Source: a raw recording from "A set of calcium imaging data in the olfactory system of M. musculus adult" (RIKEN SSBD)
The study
In vivo two-photon GCaMP imaging in adult mice of sensory neurons, their axon terminals in olfactory bulb glomeruli, and mitral/tufted cells. The collection compares activity during nasal airflow (natural breathing, artificial sniffing or continuous flow) and during odors at several dilutions.

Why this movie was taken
It is one of several trials with 'Hex' (hexanoic acid or hexanal) at 1:100, under continuous or periodic airflow; this one is labelled continuous, though the odor itself may be pulsed. Filmed: mitral/tufted cells of the olfactory bulb (dendrites in glomeruli, inferred), GCaMP variant not recorded. Both panels show the same 509 x 24 µm strip, 0.66 µm per displayed pixel. Top: gray fluorescence, fixed contrast, lightly smoothed. Bottom: dF/F against the mean of 47-52 s, blurred 4 µm: black no change, red +30%, yellow +80%, white +150% or more, blue -25%, cyan -50%. Detector offset was not subtracted; motion and bleaching are uncorrected. There are 207 frames, 0.106 s apart, each the mean of 3 scans, covering 47.0-68.8 s of a 76 s recording. Stimulus times are not recorded; odor onset near 54 s is only inferred from other sampled trials of the series. The trial was not chosen for its content and may be uneventful.

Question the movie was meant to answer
Does fluorescence along the strip change around odor presentation under continuous airflow and, if so, where, when and in which direction?

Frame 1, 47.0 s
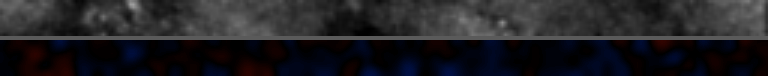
Mitral and tufted cells, the output neurons of the olfactory bulb, are at rest here under what is labelled continuous airflow. Each typically sends one apical dendrite into a single glomerulus, where its tuft receives glutamate from sensory axons that all carry the same odorant receptor. Periglomerular and short-axon cells inhibit these tufts, and granule cells inhibit the deeper lateral dendrites, so in other recordings odor can either raise or lower mitral/tufted calcium. GCaMP reports that calcium, which enters with spikes and synaptic drive and clears more slowly. Steady flow removes much of the sniff rhythm, although airflow itself can drive mechanosensitive sensory neurons, so this baseline may not be silent.

The strip shows broad, moderately fluorescent domains, probably dendritic neuropil of several glomeruli, separated by darker gaps that could be vessels or unlabelled periglomerular tissue. A few small bright spots may be thicker dendrites or small somata. Relative to baseline, the tissue shows only faint, scattered rises and falls a few micrometres across, with no glomerulus-wide change. That fits noise plus weak ongoing activity, and this frame belongs to its own reference window. The test is whether hexanoic acid or hexanal, expected near 54 s, excites or suppresses whole domains.

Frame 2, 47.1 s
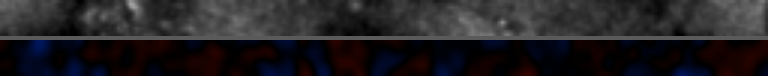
The mitral and tufted cells show no calcium event over this tenth of a second; the dendritic domains keep the same resting fluorescence. The weak rises and falls have rearranged into a new patchwork. Near one end of the strip, a patch of neuropil slightly above baseline has dropped slightly below it, with no matching change across the surrounding domain.

That reversal is probably not calcium leaving the dendrites. GCaMP signals in neurons generally take a few hundred milliseconds or more to decay, depending on the variant, and dropping below rest would also require losing part of the resting calcium signal. Photon noise in dim tissue, perhaps with slight brain movement, explains it better, so the earlier suggestion of weak ongoing activity gains no support here. A convincing odor response should exceed this flicker, last several frames and follow the outline of a glomerulus or dendrite.

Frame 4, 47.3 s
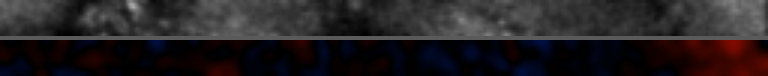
The mitral/tufted dendrites of one domain, at the end of the strip beyond a dark gap, now show a weak shared calcium rise. At 47.1-47.2 s this neuropil was near baseline; it now averages about 8% above it, reaching 16% locally, across the roughly 50 µm of the domain that lies in view, plausibly one glomerulus cut by the field edge. The rise appears within about a tenth of a second, the fast onset expected when spikes open calcium channels. The other domains keep only their weak patchwork, and the bright spots elsewhere hold their places to within about 0.3 µm, so movement of the whole field is unlikely, though a local shift or focus change remains possible.

The inferred odor onset is still seconds away, so this is probably spontaneous or airflow-driven activity. In other work, tufts sharing a glomerulus are synchronized by common sensory input, gap junctions and glutamate spillover, which could explain the spread. Unlike the earlier flicker, the rise is coherent, but it must outlast this frame and decay gradually to count as a calcium transient.

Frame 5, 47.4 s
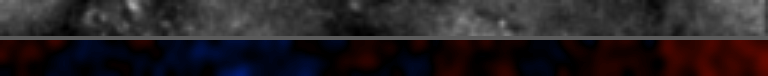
The mitral/tufted dendrites of the end domain keep their raised calcium for a second frame, so the rise passes the first test set at 47.3 s. Its strongest patch has softened while the elevation has evened out across the domain, which still averages about 7% above baseline. That persistence fits GCaMP reporting a brief, shared burst of spikes or synaptic drive, with calcium beginning to clear, but two frames are too few to measure a decay.

A different stretch of neuropil, roughly 100 µm long and beside the central dark gap, has meanwhile slipped about 3% below baseline. Lateral inhibition through periglomerular, short-axon or granule cells could lower calcium there if those dendrites were tonically active. However, so small a dip lies within this stretch's own resting flicker and needs no inhibition to explain it. The bright structures hold their places to within about 0.3 µm, so sideways brain movement is not the likely cause, although a slight focus change is not excluded.

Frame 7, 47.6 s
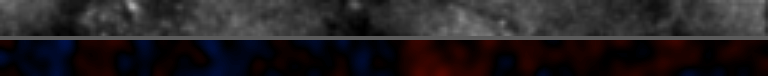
The mitral/tufted dendrites of the end domain return almost to resting calcium, while part of a second domain, beside the central dark gap on the side toward it, rises weakly. The end domain averages about 5% above baseline and is patchy at 47.5 s, then about 1% at 47.6 s, so its elevation lasted about 0.3 s. That fits a small burst of activity followed by calcium clearance, although the decay is fast for many GCaMP variants and a slight focus change could still contribute.

The second rise, only about 4-5% over some 40-50 µm, appears by 47.5 s and persists at 47.6 s. Neuropil between the two shows only weak patches, so no wave is evident. If both rises are neural, the two domains more probably have separate spontaneous or airflow-driven input, but the second is close to the size of ordinary resting flicker.

The dip across the gap has broken into shallow patches within 0.2 s, weakening the case for lateral inhibition suggested at 47.4 s.

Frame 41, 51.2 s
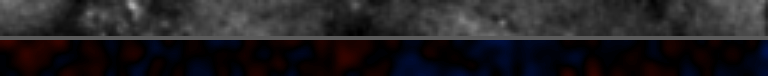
The mitral/tufted dendrites remain at rest: after 3.6 s of continuous airflow, no domain has settled at a higher or lower calcium level. The second domain, which rose near the central gap at 47.6 s, is now within 1-2% of baseline. That is not suppression, because the same neuropil was a few percent below baseline at 50.6-50.7 s, slightly above it at 50.9 s and below again by 51.1 s. The baseline also averages this whole period, so a domain that was briefly high must lie slightly below its mean at other times.

These swings amount to only a few percent once averaged over tens of micrometres. The second domain's earlier rise of 4-5% is therefore not secure. The end domain's 8% rise over three frames remains the largest and longest excursion of that domain so far, so a brief spontaneous event there is still plausible. No regular pulsing tied to breathing or sniffing appears, as expected if steady flow removes the rhythmic drive. Weak spontaneous input and photon noise probably explain the rest. The bright structures and dark gaps keep their places, so the same tissue is still in view.

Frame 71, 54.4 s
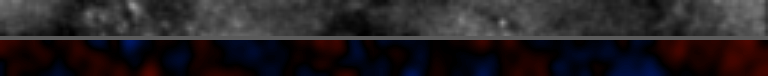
The mitral/tufted dendrites of one end domain, the side away from the bright-spot cluster and the domain that flickered at 47.3 s, may be starting to respond to odor, but the change is still very small. Their calcium signal was about 2% below baseline at 53.9-54.0 s and at baseline through 54.2 s. It then averaged about 3% above at 54.3 s and about 5% at 54.4 s. A build-up over two frames near the inferred odor onset would fit sensory axons releasing glutamate onto the tufts of one glomerulus.

This is only a weak candidate, because the rise is smaller than the 8% excursion of the same domain at 47.3 s. At 54.3 s an elevation of 1-3% also touched much of the strip, which points to shared noise or a small focus change. Neuropil just across the dark gap has since dipped a few percent in places; that is within its resting flicker and gives no evidence of lateral inhibition. The other domains show only their usual patchwork, so persistence over the next frames is the test.

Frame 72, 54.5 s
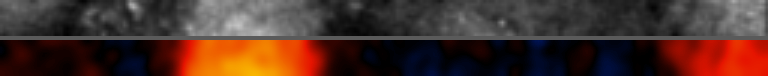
The mitral/tufted dendrites of two separate domains now respond strongly, probably to the arriving odor. In the domain between the bright-spot cluster and the central dark gap, calcium signal jumps within one frame from baseline to roughly +50-55% across some 90 µm. The end domain climbs from about 5% to about 25-35%. Its faint rise at 54.4 s may have been the first sign of this, but was too small to separate from flicker. Both domains also brighten in raw fluorescence, while the bright spots stay put, so movement cannot readily explain jumps this far above the earlier flicker.

This pattern fits sensory axons releasing glutamate onto the tufts of two glomeruli whose receptors bind the odorant, with calcium entering as mitral/tufted cells depolarize and spike. The neuropil between them keeps its weak patchwork, which argues against a spreading wave and suggests separate inputs. Its shallow dips are no evidence of lateral inhibition. A flow change at valve switching remains possible without a blank trial.

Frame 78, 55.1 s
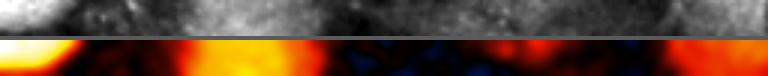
The odor, probably, now recruits mitral/tufted dendrites of several glomeruli, each on its own time course. Both early domains approach or exceed +80% by 54.6 s. The first end domain peaks near +150% in its core at 54.7-54.8 s, then falls to about +30-50%, whereas the domain before the central gap holds until 54.9 s and declines only modestly. The opposite end domain, quiet until 54.6 s, jumps at 54.7 s and climbs to +150% or more, still strong at 55.1 s.

Different receptor affinities and local inhibition could explain these latencies and durations. Sensory adaptation or periglomerular inhibition may shorten the first end response; bleaching would not spare its neighbours so selectively.

Neuropil across the dark gap from that first end domain rises only 20-25%, fading by 55.0 s, so its dip at 54.4 s was not sustained inhibition. A patch near the isolated bright spot rises about 30-40% at 54.9 s and weakens. No domain shows clear suppression.

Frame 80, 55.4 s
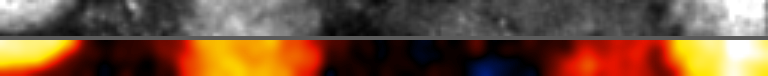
The mitral/tufted dendrites of the first end domain are excited a second time. After falling to about +30-50% by 55.1 s, their calcium signal jumps to roughly +80-100% at 55.3 s and reaches about +150% in the core at 55.4 s, with raw fluorescence brightening too. The neuropil across the dark gap follows, from near baseline to about +30% across some 70 µm, repeating its earlier weaker response alongside this neighbour. The gap itself rises less, so scattered light alone probably does not explain that.

Such rapid recovery means lasting sensory adaptation, suggested at 55.1 s, is a poor explanation for the first fall. Pulsed odor, residual breathing-linked airflow or release from brief local inhibition could each produce a second burst, peaking about 0.6 s after the first.

The domain before the central gap joins this second burst: from about +65% it regains nearly +80% at 55.3 s and is already falling at 55.4 s, turning over about a tenth of a second before the first end domain. Shared timing of input, with a small glomerulus-specific lead, explains this better than independent bursts. The opposite end domain wanes from about +95% to +80% with no second rise, so it alone among the strong responders does not follow. A shallow dip near the isolated bright spot remains within earlier flicker.

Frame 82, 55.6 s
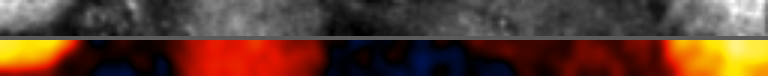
The mitral/tufted dendrites are leaving their second burst of excitation, and calcium clearance now outweighs entry in every responding domain, though not in step. The domain before the central gap falls first, from about +60% to +40-45% at 55.5 s and about +30% at 55.6 s. The first end domain keeps its bright core through 55.5 s, then drops to roughly +70-90%. Its neighbour across the dark gap also holds before fading to about +10%, which fits shared timing of input, although scattered light may contribute. The opposite end domain drops from about +80% to just under +60%, continuing the decline it began at 55.3 s without having taken part in the second burst. Its calcium therefore follows a single, slower response, as if its drive were not being renewed.

Ending sensory drive, perhaps helped by periglomerular inhibition, could produce the faster falls, which are rapid for many GCaMP variants. The unresponsive neuropil stays within 1% of baseline and the structures do not move, so a focus shift is not needed to explain them. The dips in that neuropil stay within earlier flicker, and the one near the isolated bright spot has broken up, so suppression remains unproven.

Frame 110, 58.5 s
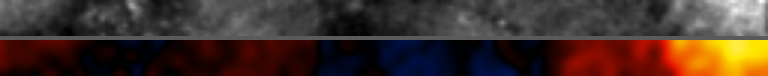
The mitral/tufted dendrites have settled into a regular rhythm in some glomeruli while another has dropped out. The first end domain has pulsed every 0.6 s, with peaks near 56.0, 56.6, 57.2, 57.8 and 58.4 s that weaken only from about +110% to +90%, and troughs near +30-45%. In the latest cycle it fell to about +30% at 58.1 s and surged above +100% in its core by 58.4 s before easing again. Its neighbour across the dark gap pulses in step, from near baseline to about +30%. The domain before the central gap keeps the same rhythm but adapts more, its peaks shrinking from about +50% to +30% and its troughs reaching baseline. It peaks just under 0.1 s ahead of the first end domain.

The opposite end domain, once near +100%, has declined smoothly to about +5-15% with almost no pulsing. Receptor saturation, sensory adaptation or local inhibition probably silenced this glomerulus while others kept following a shared drive; bleaching would not spare the equally bright first end domain. Rhythmically delivered odor or breathing-linked flow explains so regular and shared a rhythm better than purely local inhibition. The unresponsive neuropil stays within a few percent of baseline without joining the pulses, so focus change cannot explain them, and suppression remains unproven.

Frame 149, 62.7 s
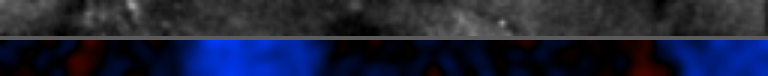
The mitral/tufted dendrites of two responding domains have passed from excitation to sustained suppression. The pulses continued at 59.0, 59.6 and 60.2 s, still reaching about +85-90% in the first end domain and +35% in the domain before the central gap, then stopped together. The domain before the gap fell straight through baseline at about 60.5 s, reached 22-23% below at 61.7 s and has already eased to about 18-20% below at 62.0-62.7 s. The first end domain crossed baseline near 61.0 s and sank more slowly to about 12-13% below. Both deficits fill the domains and dim raw fluorescence. This meets the test for suppression that earlier dips failed.

Calcium below rest most simply means that these cells were tonically active beforehand, so airflow or spontaneous firing probably supported the baseline. Afterhyperpolarization, inhibition outlasting the odor or weakened sensory drive could remove that activity. In other work, suppressed mitral/tufted calcium during odor was nearly always accompanied by reduced glutamate input (PMC8059884), which makes lost excitatory drive a serious candidate.

Bleaching could be selective, since bright GCaMP bleaches more. However, the opposite end domain also reached +150% in its core and is now near baseline, as are the intervening tissue and the neighbour across the dark gap. Recovery would further argue against bleaching.

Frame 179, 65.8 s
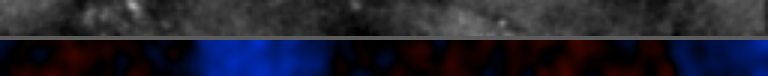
The suppressed mitral/tufted dendrites are recovering in both glomeruli, at different rates. The first end domain has climbed from about 12-13% below baseline, a level it held until nearly 64 s, to about 6-7% below at 65.2-65.8 s. The domain before the central gap has eased more slowly, from its deepest point of 22-23% below at 61.7 s to about 15%. Intervening tissue has drifted up by only about 1%, so a shared focus change cannot explain most of either gain.

Partial recovery argues against bleaching as the whole explanation in either domain, although it could still contribute to the central deficit. The suppression has lasted about five seconds, too long for GCaMP clearance alone. Inhibition, afterhyperpolarization or adapted sensory input probably holds down tonic firing and fades at a glomerulus-specific rate. No pulses have returned, and the opposite end domain stays near baseline.

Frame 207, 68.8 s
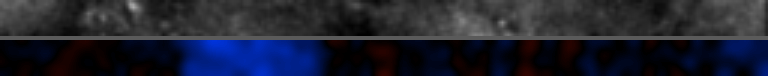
The mitral/tufted dendrites of the two suppressed glomeruli have both moved back toward rest: the first end domain is almost at resting calcium, while the domain before the central gap is still about 13-14% below. From 68.2 to 68.8 s the end domain averages only about 3-4% below baseline, close to its flicker. The central domain has gained a further 2% or so since 65.8 s and has now lost about two fifths of its maximum deficit. The intervening tissue is back at baseline without an upward drift, so a shared focus change does not explain these gains.

A deficit lasting more than eight seconds in the central domain probably means tonic firing is still held down, by persistent inhibition, afterhyperpolarization or weakened airflow-driven sensory input. Its slow easing argues against bleaching as the whole cause, although bleaching or a lasting local shift could account for part of what remains. No pulses return, and the opposite end domain stays near baseline. Overall, the probable odor excited several glomeruli, two of them and a weaker neighbour rhythmically, then left slowly reversing suppression in the two.

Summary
Mitral and tufted cells carry glomerular output, and their tufts receive glutamate from sensory axons sharing one receptor and inhibition from local interneurons. From 47.0 to 54.4 s their domain-averaged calcium varied by only a few percent. One 8% rise lasting 0.3 s in the first end domain may be a small spontaneous event. At 54.5 s, probably as odor arrived, the first end domain and the domain before the central gap became excited, followed by the opposite end at 54.7 s. Domain-averaged peaks reached roughly +90 to +115%, with cores at or above +150% in both end domains. Ten pulses about 0.61 s apart then followed, the last near 60.2 s. The first end domain and its weaker neighbour pulsed throughout. In the domain before the gap the first two pulses fused into a response of about a second, and the rest were smaller. The opposite end domain gave one response, decaying smoothly with almost no pulsing. When the pulses stopped, the domain before the gap fell to about 22-23% below baseline at 61.7 s and eased to 13% below by 68.8 s. The first end domain fell to about 13% below and nearly recovered.

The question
Yes, fluorescence changes in both directions, by domain. It rises at 54.5 s in the domain before the central gap and in the first end domain, then at the opposite end by 54.7 s; the neighbour across the outer gap responds more weakly. A patch near the isolated bright spot responds briefly at 54.9 s. By 58.5 s strong excitation persists mainly in the first end domain, with weaker pulses in its neighbour and in the domain before the gap. After 60.5 s the domain before the gap falls below baseline, and after 61.0 s so does the first end domain. Tissue between them changes little, and lateral tissue movement stays below about 0.3 µm. A second continuous-airflow trial of the same strip (Hex_21) repeats the sequence about 0.4 s later. Where, when and direction are clearly answered, but attribution to odor only partly: stimulus times and a blank trial are missing, and if the uncorrected detector offset is positive, the percentages are minimum estimates.

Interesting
1. The calcium pulses recur every 0.61 s, varying by only about 0.02 s, and are absent before and after the response. Hex_21 shows the same interval, and it matches the 0.6 s artificial sniff of the periodic trials. There, however, a weak rhythm already runs in several domains before odor, as expected if airflow itself drives them. A clock-like rhythm confined to the response under steady flow favours machine-pulsed odor over breathing or a circuit rhythm. The rhythm is certain; its source is probable, because no stimulus record exists. Record odor concentration and respiration, and image sensory axon terminals.

2. The opposite end domain was among the strongest responders early, yet it followed none of the later pulses clearly and had fallen to about +10% by 57.5 s, while the first end domain still surged. It behaves the same way in the other three trials. Receptor saturation, sensory adaptation or local inhibition is likely (moderate confidence); in other work glutamate input to some glomeruli adapts strongly as odor concentration rises (PMC8059884). Compare axon and mitral/tufted responses across dilutions, then block GABA receptors locally.

3. Suppression follows the last pulse within half a second in the domain before the gap, where troughs had stayed at or slightly below baseline. Hex_21 repeats the undershoot and its slow easing. Relative to the intervening tissue, this domain starts both trials equally bright and ends both equally dim; if the trials ran in number order, it recovered fully between them. That argues strongly against bleaching and suggests lost tonic activity (moderate to good confidence). Under periodic airflow the same domain falls below baseline during the response itself, about 20% down by 58-60 s, so suppression probably builds up under the excitatory pulses. Test with no-odor trials, electrophysiology, glutamate imaging on the same tufts, and airflow stopped.

